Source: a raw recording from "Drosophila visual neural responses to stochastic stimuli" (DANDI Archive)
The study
The authors alter ion channel expression in single cell types of the Drosophila motion-detection circuit and ask how the timing of excitatory and inhibitory inputs relates to the speed tuning of the direction-selective T4 (light edges) and T5 (dark edges) cells.

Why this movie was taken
It is one of many recordings in the collection, not chosen for what it shows. By its label (T4T5_GC6f_Mi1) it is a genetic control: Mi1 driver, no manipulation. A living female fly's optic lobe is imaged by two-photon microscopy (930 nm); T4 and T5 express GCaMP6f, brighter when calcium rises. Left: fluorescence, fixed contrast. Right: dF/F against each pixel's 25th percentile in this clip, black -96.5%, white +617%; grey is near baseline. The clip covers 0 to 59.69 s in 195 frames, each averaging 4 raw frames (about 0.31 s, assuming 13 Hz; the series header says 3 Hz), from the start of a longer session. Visual stimuli were used, but which and when is not stored. Scale unknown; orientation may be rotated or mirrored. Frames seem already motion-corrected; 39 raw frames were moved back, so black margins and jumps can occur. Stripes or uniform flicker are probably stray stimulus light.

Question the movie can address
Does calcium signal in the labelled cells change during the clip, and if so where, when and for how long?

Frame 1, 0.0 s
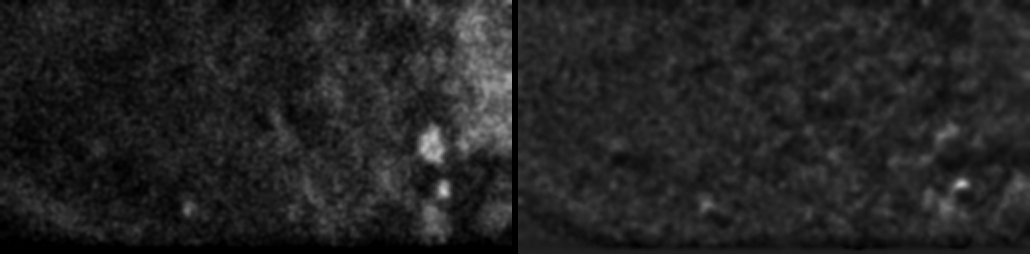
T4 and T5 are the first strongly direction-selective neurons in the fly's motion pathway. From other work, T4 dendrites in the medulla compare ON signals from neighbouring points in visual space, including cholinergic excitation from Mi1, with inhibition that arrives at a different place and time. T5 does the equivalent for OFF signals in the lobula. Both send axons to the lobula plate, whose four layers each represent one motion direction. When motion in the preferred direction depolarises a cell, calcium enters and GCaMP6f brightens; the sensor outlasts the voltage change by some hundreds of milliseconds. The study alters channels in single input types to shift input timing and speed tuning. Here Mi1 should be intact, so this fly shows the unmanipulated circuit.

At the start most of the labelled tissue is quiet, with dF/F close to its dark-grey baseline. Resting fluorescence is strongest in a broad patch, probably neuropil dense with T4/T5 processes, and in a few compact bodies beside it, which could be somata, neurite bundles or terminals. A small spot at one of these bodies is above baseline, either from local calcium or from slight tissue displacement at a bright edge. The close-up, in dim tissue, shows only noise-like mottling. One frame cannot reveal whether a stimulus is present.

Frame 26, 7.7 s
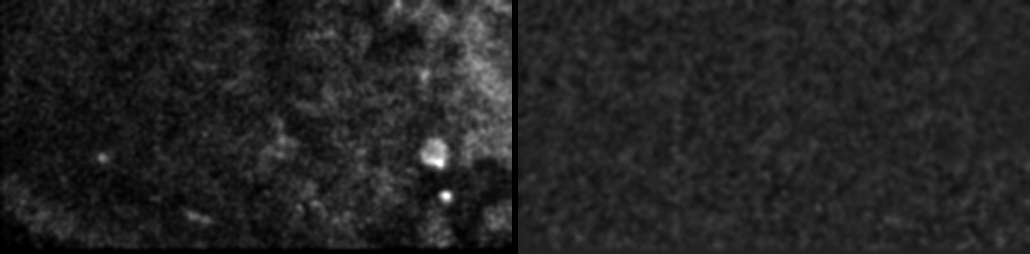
T4 and T5 stay at resting calcium through these first 7.7 s. dF/F is flat across both the broad neuropil patch and the compact bodies, with no rise beyond pixel noise, although a very brief transient could be missed. The early spot I left open was most likely tissue displacement: by 1.2 s the compact bodies have shifted together and sharpened, and the dF/F spots at their edges are gone. They then hold position and brightness, so the tissue has settled into a steady plane. The larger body stays brighter along one edge, which probably reflects where GCaMP6f is concentrated.

In other work, T4 and T5 have little spontaneous calcium activity and respond weakly to static or uniform scenes, because excitation must arrive in the right sequence to depolarise them strongly. This quiet therefore fits a blank or still screen, or motion outside these cells' receptive fields, but cannot distinguish them.

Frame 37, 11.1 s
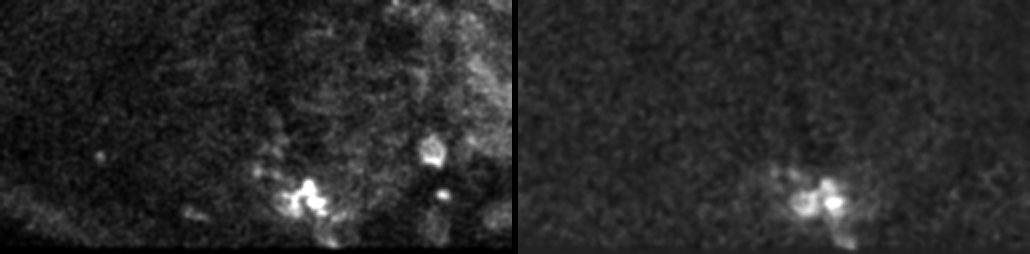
A small group of T4 or T5 processes has abruptly taken up calcium, the first clear activity in the clip. These processes were at baseline through 10.5 s, had risen about twofold at 10.8 s, and reached several hundred percent dF/F by 11.1 s. Several adjoining compartments brighten together, with fainter spots beside them and a branch running toward the tissue margin, while the broad neuropil patch and compact bodies stay near baseline.

The compartments are probably boutons or neurite segments of one or a few neighbouring cells, opening voltage-gated calcium channels as they depolarise. Because T4 and T5 are retinotopic, a local rise would fit a moving edge crossing a small receptive field in the preferred direction; a full-field flash would not obviously pick out so few processes, and in other work T4 and T5 hardly respond to flashes (PMC13211874). The timing points to the screen: in four of five other control flies, calcium also first rises strongly at about 10.8 to 11.4 s after the start of recording. Flies do not share spontaneous activity, so a shared stimulus is the likely drive. The compact bodies shift only slightly, so displacement alone is an unlikely cause, although a process entering the focal plane cannot be fully excluded.

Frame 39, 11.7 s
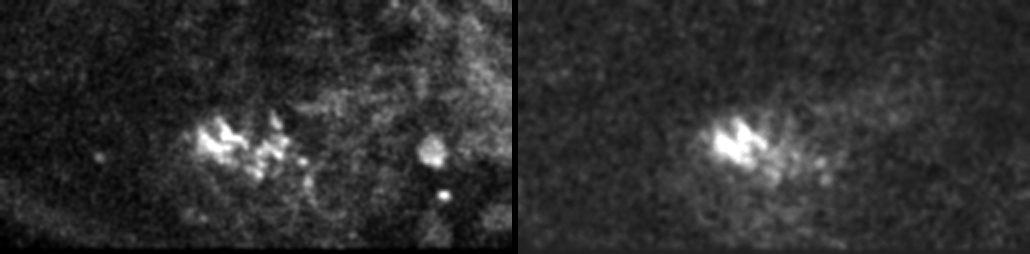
Calcium activity is now passing from one group of T4/T5 processes to the next. The group active at 11.1 s has lost most of its signal by 11.4 s, while adjacent processes farther from the tissue margin light up. By 11.7 s a third, larger cluster beyond those is the brightest, and the second has fallen to about half its peak. The compact bodies hold position throughout, so tissue displacement or a process entering the focal plane, left open earlier, is now unlikely.

T4 and T5 terminals are retinotopic, so this sequence is best explained by a moving edge or bar that excites neighbouring columns in turn. A full-field flash would activate them together, and a spontaneous wave would not be expected to coincide with bouts in other flies. Each group falls with a half-time of about 0.2 s, as expected for brief input followed by calcium clearance, although this depends on the uncertain frame rate. A faint diffuse rise also extends toward the broad neuropil, perhaps in connected neurites or weakly driven cells.

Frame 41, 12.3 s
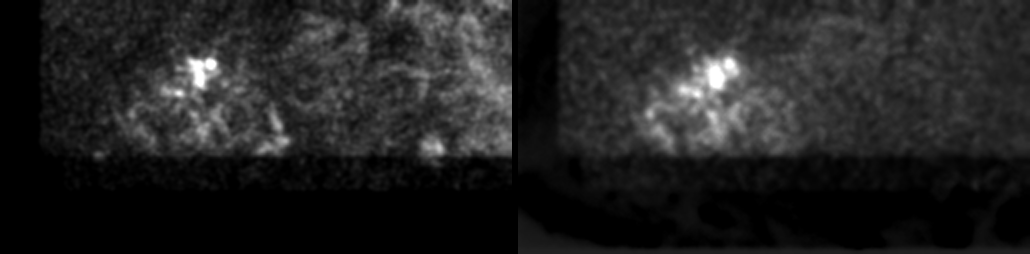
T4/T5 activity keeps moving inward while the brain itself shifts. At 12.0 s the third cluster is still high, now resolving into separate elongated processes, and a short process beside it, on the side of the compact bodies, reaches its peak after a weaker start at 11.7 s. The second group meanwhile keeps falling. By 12.3 s all of these have faded, the strongest calcium lies in a compact cluster farther from the tissue margin, and a loose arc of processes around it stays weakly raised. One edge crossing neighbouring columns explains this, with a front wide enough to drive more than one column at a time; no second edge is needed.

The black margins mean the raw field moved far, probably because the fly moved. Once realigned, the larger compact body and the broad neuropil keep their place, and the neuropil keeps its fine texture about as well as in quiet periods, so neither sideways drift nor a change of depth accounts for the relocated activity. The strip nearest the margin, including the site of the first group, is lost, so renewed calcium there would go unseen.

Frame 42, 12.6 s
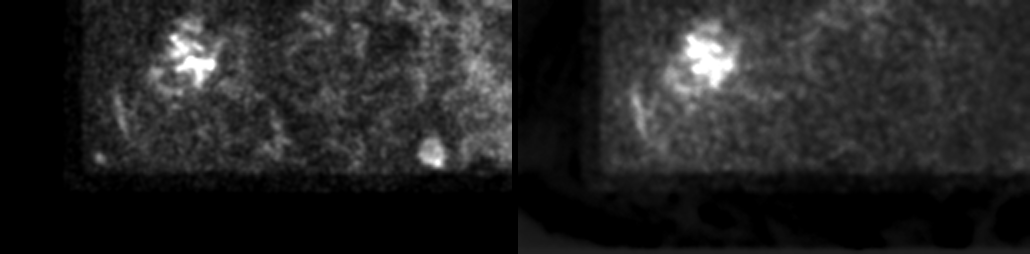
T4/T5 calcium is now concentrated in one strongly active territory. The compact cluster seen at 12.3 s has become a larger, branched group of touching processes, saturated in dF/F, while the loose arc of weakly raised processes on its margin side has mostly returned towards baseline. The branching suggests an arbor of one cell, or a few neighbours, strongly depolarised together. This fits an edge reaching their receptive fields as drive to the preceding columns ends, with GCaMP6f still accumulating signal.

The tissue is still displaced, but the growth is calcium. The small compact body lies in the strip lost to the shift, and the larger one, partly hidden by that strip at 12.3 s, is whole again; the broad neuropil keeps its texture, so nothing indicates a change of depth. A thin, straight process also brightens to the side of the active territory away from the compact bodies, probably a neurite of another responding cell. The broad neuropil stays near baseline, so activity remains local rather than field-wide.

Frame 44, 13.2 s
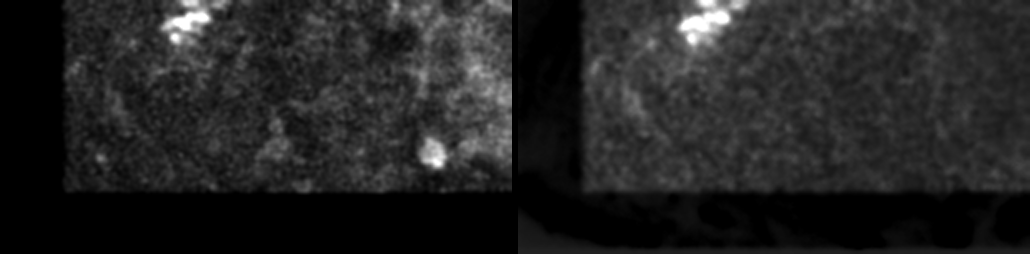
Calcium activity in the T4/T5 processes keeps travelling in the same overall direction, and the active group now runs off the edge of the imaged field. By 12.9 s much of the branched territory seen at 12.6 s has begun to dim, while processes just beyond it are saturated. By 13.2 s the peak has advanced again and the territory has dropped to well under half. Since 10.8 s the front has advanced steadily, at about 0.3 field heights per second, as an edge at constant speed would drive it. The compact bodies and neuropil shift only slightly, so drift cannot carry the signal along. A travelling edge driving successive retinotopic columns therefore remains the best explanation.

The abandoned groups fade with a half-time of about 0.2 s if frames last 0.31 s. That is close to the 0.3 s or so reported for GCaMP6f in other neurons (PMC5138832), so sensor and clearance kinetics can account for it once drive ends. The thin process beside the active territory also dims and breaks up, probably through falling calcium. The broad neuropil stays near baseline. With the front leaving view, its full duration and extent cannot be measured here.

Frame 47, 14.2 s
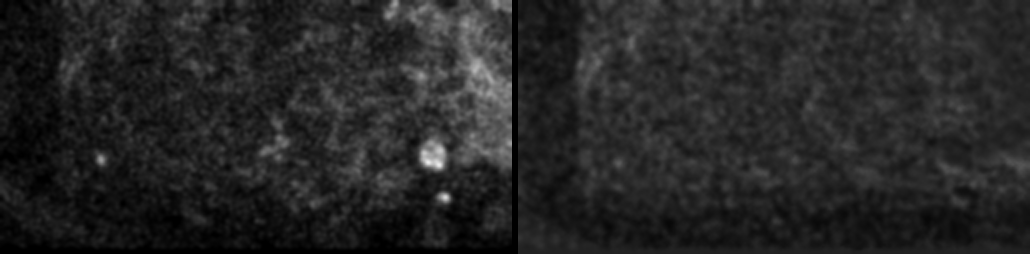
The visible bout of T4/T5 calcium activity ends here, roughly 3 s after it began at 10.8 s. The processes saturated at 13.2 s fall to a weak remnant by 13.5 s and are almost at baseline by 13.8 s. The remnant keeps their outline, so calcium is fading in place. Most likely the cells repolarise once drive stops, and calcium extrusion and unbinding from GCaMP6f clear the signal. The larger compact body stays in place and focus, making loss by tissue movement less likely. Activity may continue beyond the field edge. No large new group lights up; only thin, faint process-like streaks remain on the side away from the compact bodies, probably neurites of weakly driven cells.

The missing strip returns at 14.2 s as the raw field moves back, and the small compact body reappears within it. Weak dF/F streaks beside it are probably displacement.

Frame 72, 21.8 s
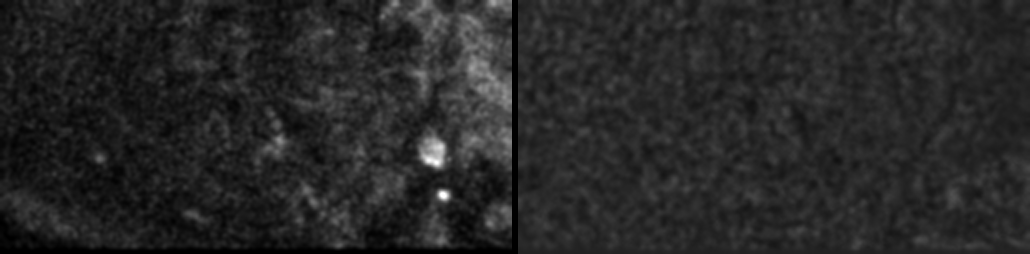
T4 and T5 are back at resting calcium and stay there, with no second bout in the roughly 8 s since the last one faded. A last pair of thin streaks, away from the compact bodies, is still raised at 14.5 s and almost gone at 14.8 s. By 15.4 s dF/F is flat across both the neuropil and the previously active processes, and it remains so to 21.8 s, although a very brief transient could be missed. The cells have therefore cleared their calcium load without lingering elevation, as expected if pumps and exchangers restore resting levels once depolarisation stops. Cells this quiet at rest are probably receiving no effective preferred-direction motion within view. The stimulus could be absent, static, elsewhere or moving in a direction these cells do not prefer. Most of the other control flies are also quiet over these seconds, which fits a pause in effective stimulation.

The brain settles as well. The small compact body is back at full brightness by 14.5 s, and after a shorter second jump cuts off the edge of the field at 15.1 s, the tissue holds a steady position and focus.

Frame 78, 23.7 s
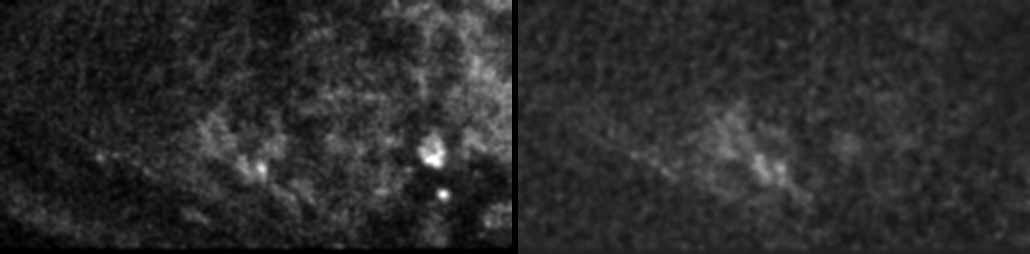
A second bout of calcium activity begins in T4 and T5, weaker than the first but along a longer front. The cells are at rest through 22.8 s. By 23.1 s a long, thin band of processes near the tissue margin has risen, together with two separate clusters, one beside the larger compact body. By 23.4 s the band and that cluster are fading, while the other cluster's activity extends inward, away from the margin. By 23.7 s the activity is strongest in this inner group, and the band is only a trace.

The compact bodies stay still, so these are calcium changes. The band runs along the margin and is not the thin process seen at 12.6 s, which lay deeper and at a steeper angle. Simultaneous onset at separate sites suggests an extended edge, or shared drive to several T4/T5 compartments or layers; the inward shift then fits motion across neighbouring columns. Onset comes about 12 s after the first, and four of five other control flies also start a second bout at 23 to 24.5 s, so a stimulus timed from the start of recording is the likely cause.

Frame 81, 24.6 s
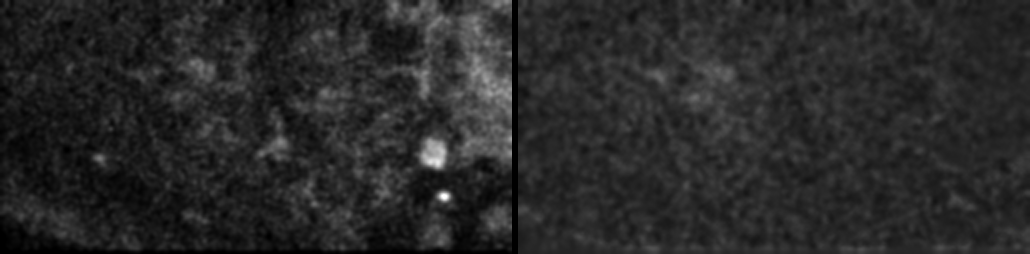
The second bout of T4/T5 activity moves inward as it weakens, and is faint but still travelling about 1.5 s after its onset. By 24.0 s calcium has fallen in the brightest compartments of the inner group, the margin band is gone, and adjoining processes farther from the margin are now strongest. By 24.3 s a weak, diffuse patch remains, its peak slightly farther inward, and by 24.6 s there are faint traces beyond it. Handover between neighbours again fits an edge crossing successive columns, travelling away from the margin as in the first bout and at nearly the same speed.

Peak dF/F has roughly halved since 23.4 s while the front keeps moving, so the edge itself probably continues and it is the drive to these cells that drops: the columns reached now may hold few processes in this plane, or cells that respond less to this edge. A separate short process nearer the broad neuropil rises only around 24.0 s, perhaps a briefly driven cell. The compact bodies stay in place.

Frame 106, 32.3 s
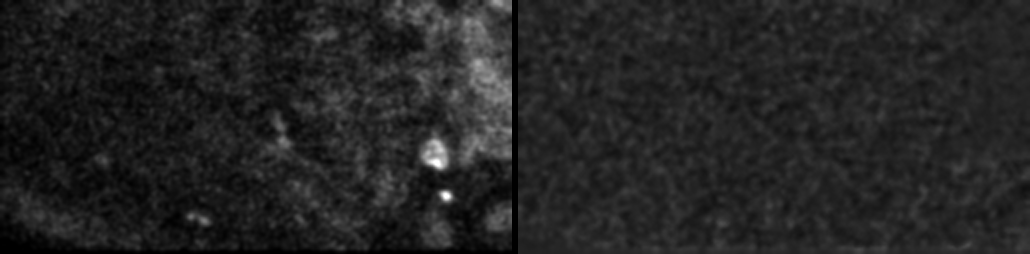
T4 and T5 finish the second bout, return to resting calcium and stay there. The faint patch still visible at 24.6 s does not simply fade in place: between 24.9 and 25.5 s weak activity passes through processes farther inward until it nears the field edge, about where the first bout left view, and it is gone by 25.8 s. This bout therefore lasted about 2.5 s and crossed the same span as the first. dF/F then stays flat to 32.3 s in both the previously active region and the broad neuropil, although a very brief transient could be missed. The weak trace beside the small compact body lasts to 25.8 s and vanishes by 27.1 s; at such a bright edge, slight displacement explains it better than calcium.

As after the first bout, the cells show no lingering rise or rebound, so clearance by pumps and exchangers probably keeps up once drive ends. Two brief bouts separated by long silence fit intermittent stimulation better than continuous motion within these receptive fields. Most other control flies responding at the same times makes sporadic spontaneous activity unlikely.

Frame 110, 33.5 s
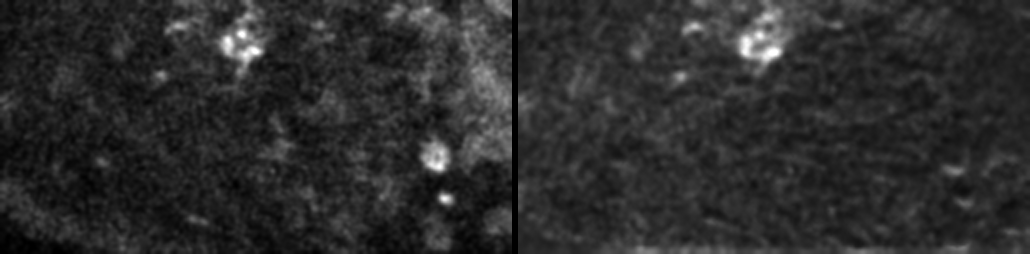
A third bout of calcium activity begins in T4 and T5 after about 7 s of rest. The cells are still near baseline at 32.9 s. By 33.2 s calcium has risen in a few separate processes, some right at the edge of the field opposite the tissue margin. By 33.5 s a compact cluster just inside that edge is saturated in dF/F, while one of the first processes has dimmed and two small spots nearby have appeared. The cluster's bright compartments surround a dimmer core, probably boutons or neurite segments of a few adjoining cells.

The inward spread suggests an edge travelling toward the margin, opposite to the first two bouts, which would recruit cells with a different preferred direction; one step is thin evidence. Onset comes about 10 s after the second, so a strict 12 s rhythm looks unlikely, though intermittent stimulation still fits.

Streaks at the compact bodies indicate slight tissue movement, too small to explain the cluster. The weak, diffuse rise around it could be calcium, movement or stray light.

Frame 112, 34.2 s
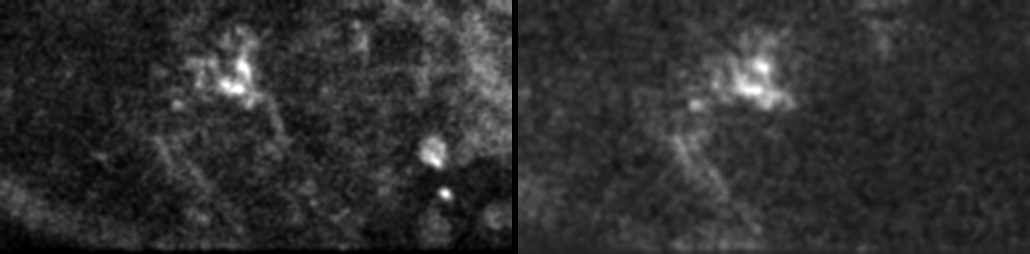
The third bout of T4/T5 calcium activity spreads toward the tissue margin, strengthening the direction I inferred from a single step at 33.5 s. By 33.8 s the cluster's dim core has partly filled and saturation reaches its margin side, with a thin strand leading to two small spots. By 34.2 s its outer part, near the field edge, has faded, and the peak lies farther toward the margin in an irregular group of processes. An edge crossing successive columns opposite to the first two bouts would explain this, probably driving cells with a different preferred direction.

Separately, long, thin neurites nearer the margin gain calcium, first as a short segment at 33.8 s, then as roughly parallel strands by 34.2 s. These are probably axons or connecting neurites of neighbouring cells. Voltage should spread along them far faster than this lengthening, so staggered recruitment or slow GCaMP6f accumulation is likelier than signal conduction. The compact bodies barely move and their dF/F streaks largely vanish, though slight refocusing could help reveal the strands.

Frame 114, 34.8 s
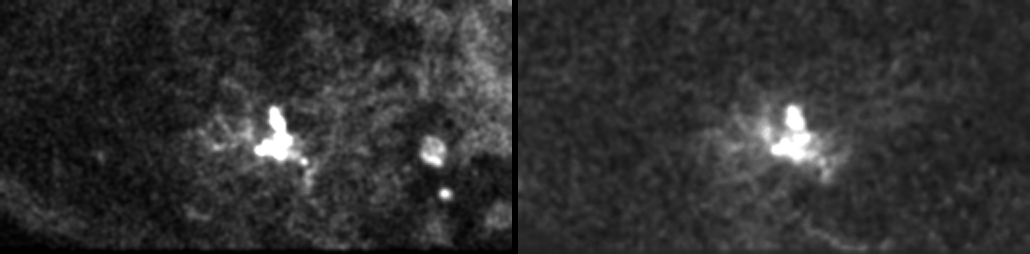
The third bout of T4/T5 activity advances toward the tissue margin and then builds in place. By 34.5 s the group that peaked at 34.2 s has dropped to a weak trace, while a ring of distinct compartments just margin-ward is strongly active. By 34.8 s the side of the ring away from the compact bodies has faded, but its other compartments keep their positions, saturate and merge, and a short beaded process beyond them brightens. The handover still fits an edge crossing successive columns, whereas the growth in place suggests sustained drive to the same one or few cells, with GCaMP6f accumulating signal. The swollen, beaded shapes resemble boutons on terminal branches.

The long, thin neurites fade by 34.5 s and are nearly gone by 34.8 s while the compact bodies hold still, so falling calcium is likelier than refocusing. A faint curved process at the margin appears only at 34.8 s, perhaps newly recruited. The haze around the active cluster may be weakly driven neighbours or out-of-focus light.

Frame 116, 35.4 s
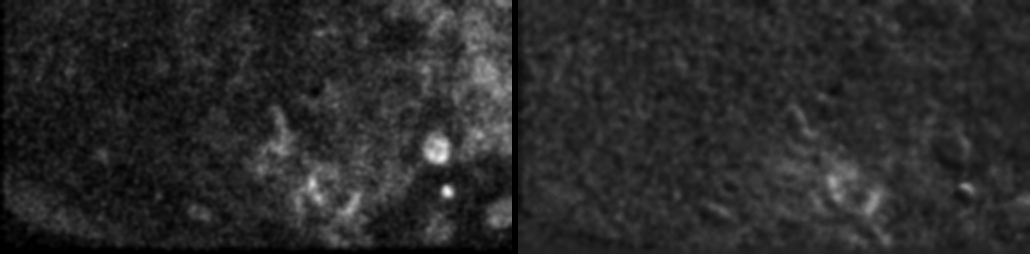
The third bout of T4/T5 activity hands over once more, then weakens sharply about 2 s after it began. By 35.1 s calcium in the saturated cluster has fallen to a weak residue of separate beads, probably boutons, while the short beaded process beyond it is now strongest. By 35.4 s that process has dimmed too, leaving a moderate, broken ring of processes still nearer the tissue margin. An edge leaving one column for the next explains this sequence, and the overall margin-ward direction holds, with a drift toward the compact bodies. The front moves at about the speed of the first bout, in reverse.

The curved process at the margin strengthens and lengthens at 35.1 s, confirming that it was recruited, probably as a neurite of another responding cell, and is gone by 35.4 s.

The brain shifts slightly in that last frame and the compact bodies gain displacement edges. The shift is sideways, much smaller than the distance the activity has moved and against its direction, and the neuropil keeps its texture, so the dimming and the new ring are mainly calcium.

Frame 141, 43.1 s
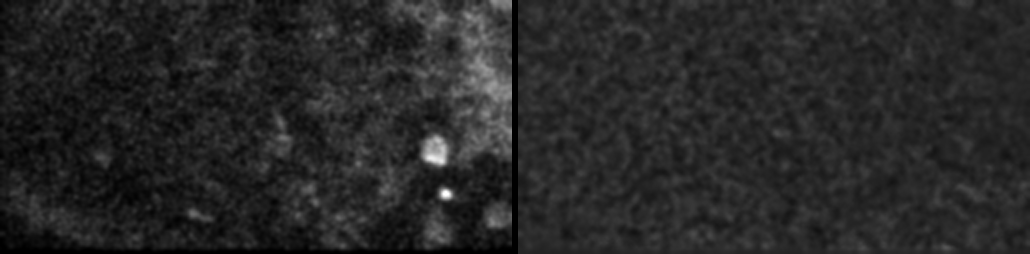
The third bout of T4/T5 calcium activity ends, and the cells return to rest and stay there. At 35.7 s the last processes to respond are those nearest the tissue margin, at the site where the first bout began, so this bout has retraced much of the first bout's territory in reverse. They are faint at 36.0 s and at baseline by 36.6 s, giving a bout of about 3 s. dF/F then stays flat to 43.1 s in these processes and in the broad neuropil, apart from one thin, faint process away from the compact bodies that shows for a single frame at 37.2 s. A very brief transient could be missed, but a bout as long as the earlier ones should have shown.

The short process remains dimly visible at rest, so it was in the plane all along; its brief rise at 35.4 s was therefore calcium, displacement or both. The compact bodies have lost their displacement edges, so the brain has settled again.

After three bouts, the cells still show no lingering calcium or rebound, which suggests that clearance keeps pace once drive stops. Short, local responses, long silences and a third bout shared with four of five other control flies at 32.5 to 34.5 s favour intermittent motion stimuli.

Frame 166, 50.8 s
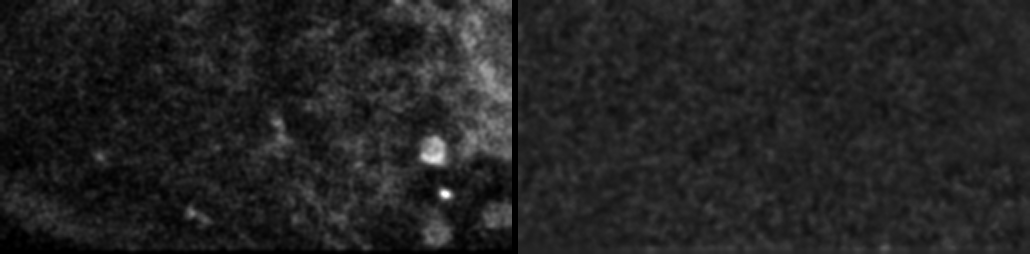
A fourth, weaker bout of calcium activity crosses T4 and T5 from the far field edge to the tissue margin, then they return to rest. The cells are at baseline at 44.9 s. A trace appears at 45.2 s at the edge opposite the margin, a group there is brightest at 45.8 s, and activity passes through weakly raised processes to the short process nearer the margin at 46.8 and 47.1 s. At 47.4 to 48.0 s it ends in a long, thin band along the margin and a patch beside the larger compact body, faint at 48.3 s and gone by 48.6 s. The short process brightens within its resting outline while the compact bodies hold nearly still, so this is calcium rather than displacement.

The margin-ward path repeats the third bout's direction. It also ends where the second bout began, in a similar band and flanking cluster, so the second and fourth bouts run over much the same ground in opposite orders, as expected if edges moved in opposite directions.

Onsets now lie roughly 10 to 12 s apart, and at least three other control flies respond between 45.5 and 47 s, so a repeated stimulus is far more likely than sporadic spontaneous firing.

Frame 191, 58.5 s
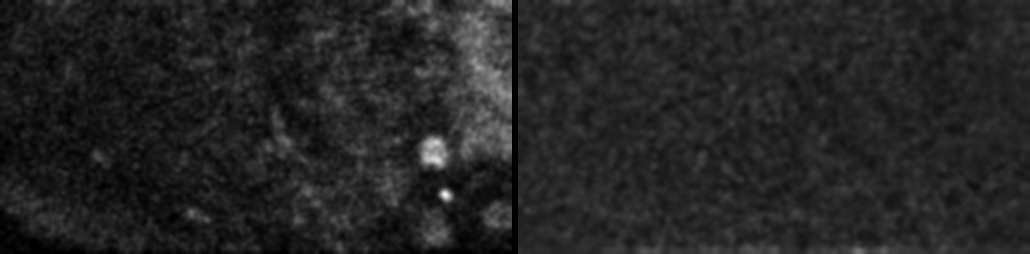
T4 and T5 stay at resting calcium from 50.8 to 58.5 s, and the fifth bout that a 10 to 12 s spacing predicted, at about 55 to 57 s, does not appear. dF/F remains flat in the broad neuropil and in the processes that responded earlier, including the short process nearer the margin, which is still dimly visible and so has not left the plane. A very brief transient could be missed, but a bout lasting 2 s or more should have shown. Small spots beside the small compact body at 56.0 s are probably slight displacement at its bright edge.

Silence here need not mean a blank screen. Three other control flies show small rises at about 56 to 57.5 s, so a stimulus may have come that these cells do not prefer, or that fell outside the receptive fields in this plane. T4 and T5 would then be quiet because of their tuning. The lack of lingering calcium again suggests that clearance keeps pace once drive ends.

